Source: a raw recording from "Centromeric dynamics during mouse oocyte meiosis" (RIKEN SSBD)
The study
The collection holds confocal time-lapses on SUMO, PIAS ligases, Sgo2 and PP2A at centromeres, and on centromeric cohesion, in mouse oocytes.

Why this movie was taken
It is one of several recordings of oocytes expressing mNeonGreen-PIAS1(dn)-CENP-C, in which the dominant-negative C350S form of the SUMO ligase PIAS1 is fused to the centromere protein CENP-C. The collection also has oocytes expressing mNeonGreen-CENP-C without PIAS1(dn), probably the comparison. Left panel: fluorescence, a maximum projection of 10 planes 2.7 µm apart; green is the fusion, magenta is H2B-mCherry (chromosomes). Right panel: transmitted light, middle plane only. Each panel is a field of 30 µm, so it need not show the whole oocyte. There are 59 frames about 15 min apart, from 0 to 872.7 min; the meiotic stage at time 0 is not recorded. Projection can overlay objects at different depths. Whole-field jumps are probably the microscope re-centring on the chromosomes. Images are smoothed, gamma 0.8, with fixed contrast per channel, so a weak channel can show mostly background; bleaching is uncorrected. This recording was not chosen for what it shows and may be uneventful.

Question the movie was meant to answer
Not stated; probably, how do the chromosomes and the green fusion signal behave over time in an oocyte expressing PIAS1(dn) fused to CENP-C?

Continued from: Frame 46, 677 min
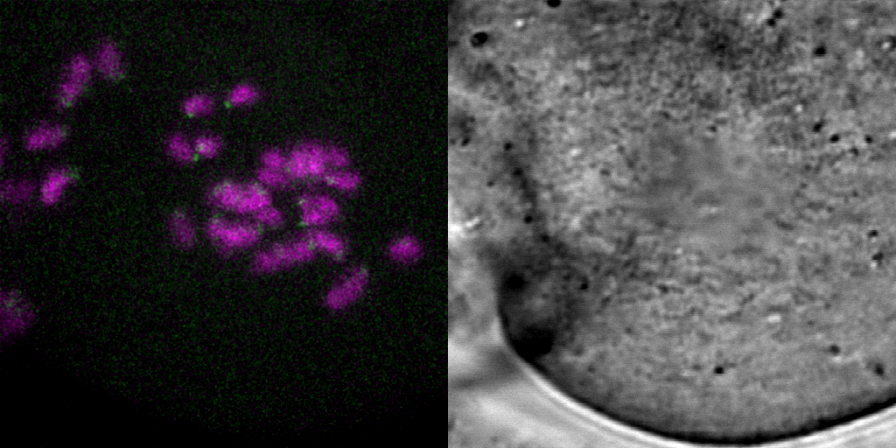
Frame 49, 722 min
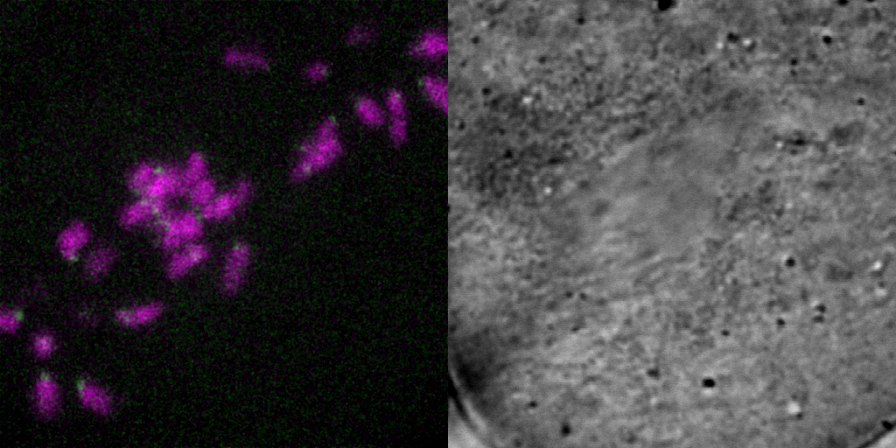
The meiosis II spindle is now spreading its chromosomes along one axis instead of collecting them at an equator. The loose group of 692 min narrowed and sent bodies out on both sides by 707 min. By 722 min, small condensed bodies extend far in both directions from a central cluster, roughly along the line of the elongated, faintly striated organelle-poor zone. That fits a bipolar spindle pulling poorly paired chromosomes toward either pole. No two compact sets have formed, so this is not an orderly anaphase II.

The cluster has become a rosette, with several PIAS1(dn)–CENP-C foci around a small central gap and arms outward, probably centromeres gathered on local microtubules. One isolated elongated body carries a focus at each end along the spindle axis, possibly sisters still joined and under tension, or two overlapping chromatids. Other bodies have a single focus, not always facing the cluster. About 25–30 are countable, still supporting partial early sister separation without proving that PIAS1(dn) caused it.

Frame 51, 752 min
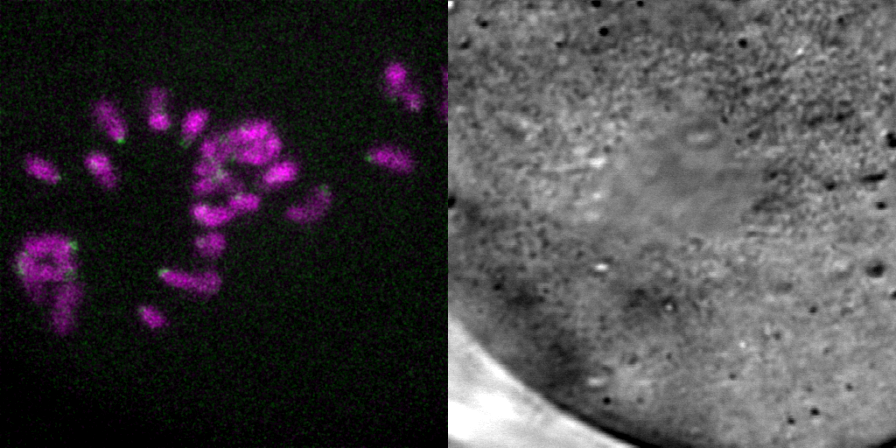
The meiosis II chromosomes have not stayed strung along one axis; many are now arranged around a shared centre, still without a plate or two anaphase sets. The rosette seen at 722 min had opened into small groups and scattered bodies by 737 min. By 752 min part of the complement forms a broad arc around a chromosome-free space several micrometres wide, next to a regathered cluster. Most bodies on the arc turn their PIAS1(dn)–CENP-C focus toward that space and their arms outward, as expected if one microtubule focus, perhaps a spindle pole or aster, holds centromeres by one-sided attachment. This weakens the simple pole-to-pole pulling proposed at 722 min, although a bipolar spindle tilted in the projection remains possible.

Near the cortex, a compact ring of chromatin carries foci on its outer edge, so that local group is oriented differently. About 25 condensed bodies remain countable, many with a single focus, consistent with partial early sister separation but not proving that PIAS1(dn) caused it.

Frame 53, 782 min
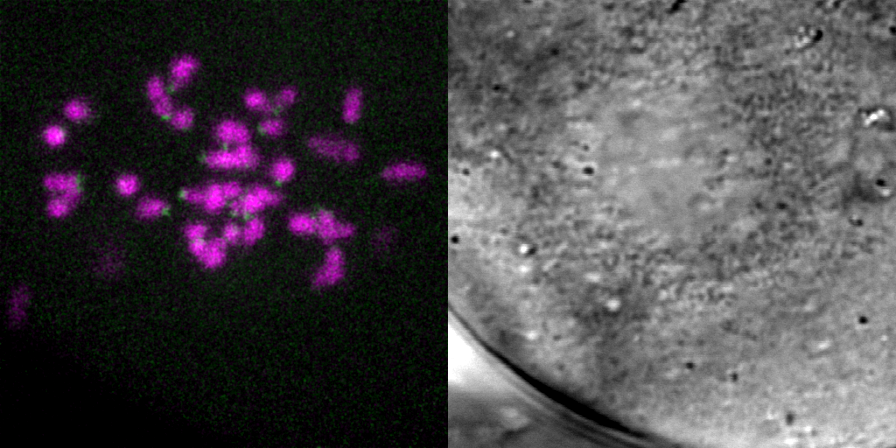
The meiosis II spindle has again drawn part of its complement to the middle without retaining the rest. The arc around a chromosome-free space had already broken into small groups by 767 min, so any single microtubule focus there was short-lived or had moved. By 782 min several central rods lie nearly parallel to one another and to faint striations in the organelle-poor zone, stacked across that axis with PIAS1(dn)–CENP-C foci at some of their ends. This favours a bipolar spindle over the lone aster suggested at 752 min. Some rods could be sister pairs still joined and under tension, although overlapping chromatids would look similar.

Well-separated bodies flank this column on both sides, as expected if single chromatids are pulled from one side and cannot stay at the equator. Roughly 30 or more condensed bodies are now countable, strengthening the case for partial early sister separation. Unequal segregation still cannot be excluded, and PIAS1(dn) is not shown to be the cause. No anaphase II has begun.

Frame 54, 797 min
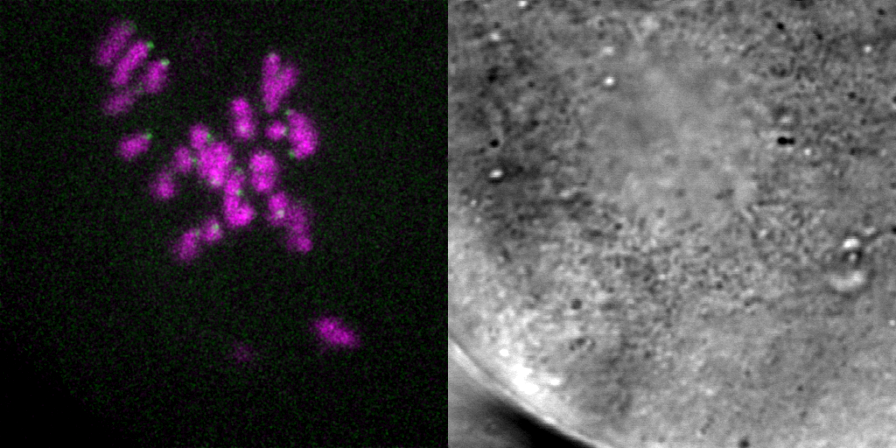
The meiosis II spindle has lost the partial alignment of 782 min: the central rods no longer stack in parallel but form a loose cluster at mixed angles, with several PIAS1(dn)–CENP-C foci among them. Any sister pairs under bipolar tension there were therefore held only briefly, or the spindle has turned. The organelle-poor zone persists, but its striations are no longer clear, and the cytoplasm around it has shifted, so some of the change may be cell rotation.

A separate row of four short rods, with a fifth nearby, now lies beside the zone. At least three carry a single focus on the same side, facing the zone more than the cluster. They are probably chromatids pulled from one side by shared microtubules, arms trailing. A lone body remains well outside, toward the cortex.

About 25 bodies are distinguishable, fewer than at 782 min, probably through overlap or loss from the imaged volume. Early sister separation remains likely but partial, and no anaphase II has begun.

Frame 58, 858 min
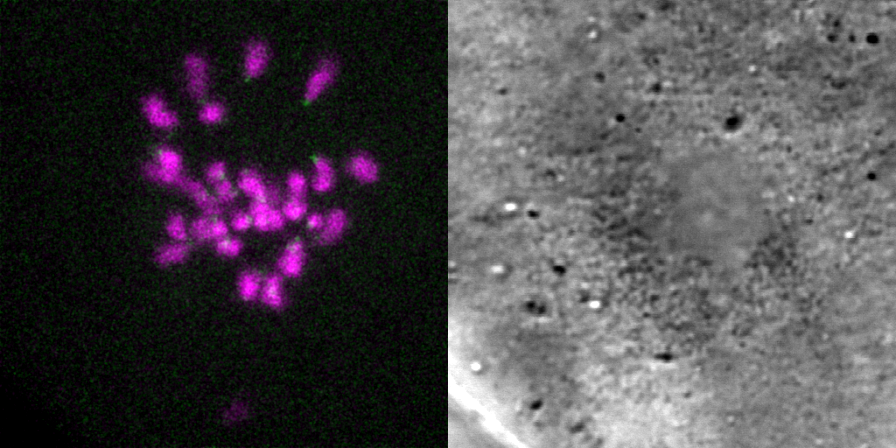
The meiosis II spindle still gathers chromosomes without holding them, about seven hours after anaphase I. In normal mouse oocytes a stable metaphase II plate usually forms well before this. The cluster tightened at 813 min, loosened by 828 min, then flattened by 858 min into a ragged band with bodies on both sides. This is not a plate, and no anaphase II has begun.

On the side away from the cortex, several outliers turn PIAS1(dn)–CENP-C foci inward, across a chromosome-free gap from the band, while one body beside the band points its focus back into that gap. Centromeres may again be drawn to a temporary microtubule pole there, as proposed at 752 min, though the organelle-poor zone, now smaller and rounder, lies mainly beneath the band. Its shrinkage could mean a shorter spindle, or one seen nearer end-on.

A curved body at 843 min with a focus at each tip could be a still-joined pair or two touching chromatids. Roughly 30 bodies remain countable, supporting partial early sister separation, cause unproven.

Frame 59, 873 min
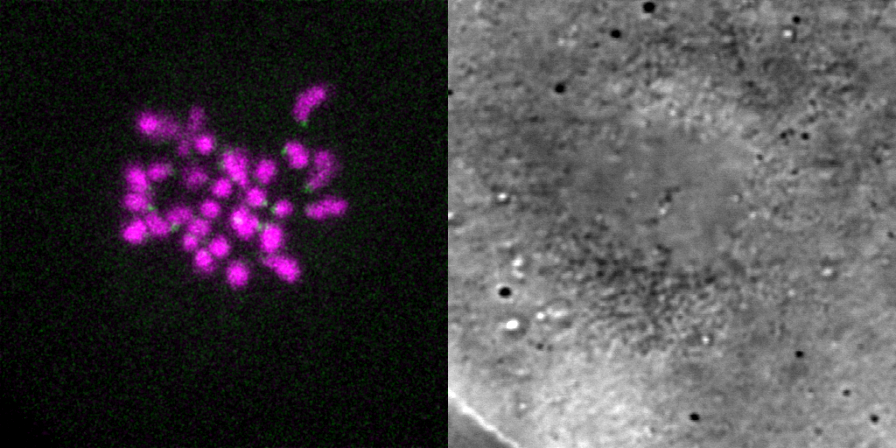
The meiosis II spindle has drawn many scattered chromosomes back over the organelle-poor zone, but the recording ends without a clear plate. The ragged band of 858 min has spread into a looser field about 15 µm across, and most distant bodies are now at its edge. One curved outlier still points its PIAS1(dn)–CENP-C focus toward the group, arms trailing, as expected from one-sided pull. Because many bodies look round, a plate seen face-on is possible, but the outliers and sideways-facing foci argue against a well-ordered one. Anaphase II would not be expected in any case, because unfertilized eggs arrest at metaphase II.

The organelle-poor zone is broad again, so its earlier shrinkage was probably tilt or focus rather than a shorter spindle.

About 30 bodies remain countable, mostly single. Two near the centre face each other focus to focus, and could be sisters still close or unrelated chromatids. Overall, homologues separated, but meiosis II alignment failed to stabilise, probably through partial early sister separation. A companion oocyte with CENP-C alone regathered its chromosomes into a compact group, while three others with PIAS1(dn)–CENP-C also scattered theirs in meiosis II. This points to the fusion, but rests on few cells.

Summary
In meiosis I, chiasmata and arm cohesin hold homologues together until separase cuts arm cohesin. Centromeric cohesin, normally protected by Sgo2–PP2A, should keep sisters paired for meiosis II. This oocyte left prophase arrest by 30 min, when its nucleolus disassembled and its nuclear barrier failed, and its bivalents condensed by 60–90 min. PIAS1(dn)–CENP-C, dimmer in the nucleus until then, reached chromatin strongly at 45 min and became largely restricted to centromeric foci. Most bivalents were stretched between opposite poles by 181–256 min, and the last two outliers joined by 271 min. The plate stayed uneven, with one small body lying poleward at 286 min and again from 331 min. Anaphase I appeared between 406 and 421 min, and a furrow then divided the cell. The tracked daughter kept its chromosomes condensed, without a visible nucleus. From 512 min they scattered, gathering only loosely and never holding a clear plate. About 25–30 bodies, many with a single focus, suggest that some sisters had separated early. No anaphase II occurred by 873 min, as expected without fertilization.

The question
The movie answers the descriptive question clearly for this one cell, but the effect of PIAS1(dn) only partly. The fusion loaded at 45 min, largely left the arms by about 135 min, and marked centromeres throughout. Its foci dimmed slowly in meiosis I, dropped at 497–512 min as the chromosome mass opened, then stayed roughly steady. A companion oocyte with CENP-C alone showed similar arm coating, clearing and late dimming, so these need no PIAS1(dn). Homologues bi-oriented and separated (256–421 min), so centromeric PIAS1(dn) did not block meiosis I. Meiosis II alignment failed (587, 722 and 873 min). Three other PIAS1(dn)–CENP-C oocytes also scattered their meiosis II chromosomes, whereas the companion control regathered within about 2.5 hours of anaphase. This fits weakened centromeric cohesion: oocytes lacking Sgo2 segregate homologues, but their sisters then fall apart and cannot come under tension in meiosis II (PMC5612927). A PIAS1(dn) effect is therefore likely, but only one of the controls examined reached meiosis II, and cohesin, Sgo2 and SUMO are not shown, so the mechanism remains open.

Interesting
1. More than 20 small bodies, many with one focus, appear after anaphase I (557–873 min). Isolated ones carry a median of about 0.36 of a bivalent's H2B signal, against 0.52 in the companion control, where sister pairs should give 0.5 and single chromatids 0.25. Some sisters probably separated early (moderately sure), with others still paired; unequal segregation could add bodies. Two other PIAS1(dn) oocytes gave 0.32–0.37, but one gave 0.57 and scattered anyway, so scatter may not require full separation. Chromosome spreads with kinetochore and Rec8 staining would distinguish these. Rescue by tethering Sgo2 at centromeres would test lost protection.

2. One small body stayed poleward of the plate from 331 to 406 min, and probably through anaphase at 421 min. With about a third of a bivalent's H2B signal, it may be a small homologue or a chromatid freed before anaphase I, implying weak arm cohesion or a missing chiasma (low to moderate confidence). Another PIAS1(dn) oocyte also had a small body at the edge of its plate before anaphase. Faster three-dimensional tracking and chiasma counts in matched oocytes would test this.

3. The fusion was lower in the nucleus than in the cytoplasm until breakdown, whereas CENP-C alone already marked centromeres there. PIAS1(dn) therefore probably acts at centromeres only after meiosis resumes, too late to alter prophase events (moderate confidence). After breakdown it coated chromosomes at 45–60 min, then withdrew to centromeres; excess protein or DNA binding by CENP-C could cause this. A dose series, CENP-C DNA-binding mutants and a version forced into the nucleus would separate early from late and arm from centromere effects.

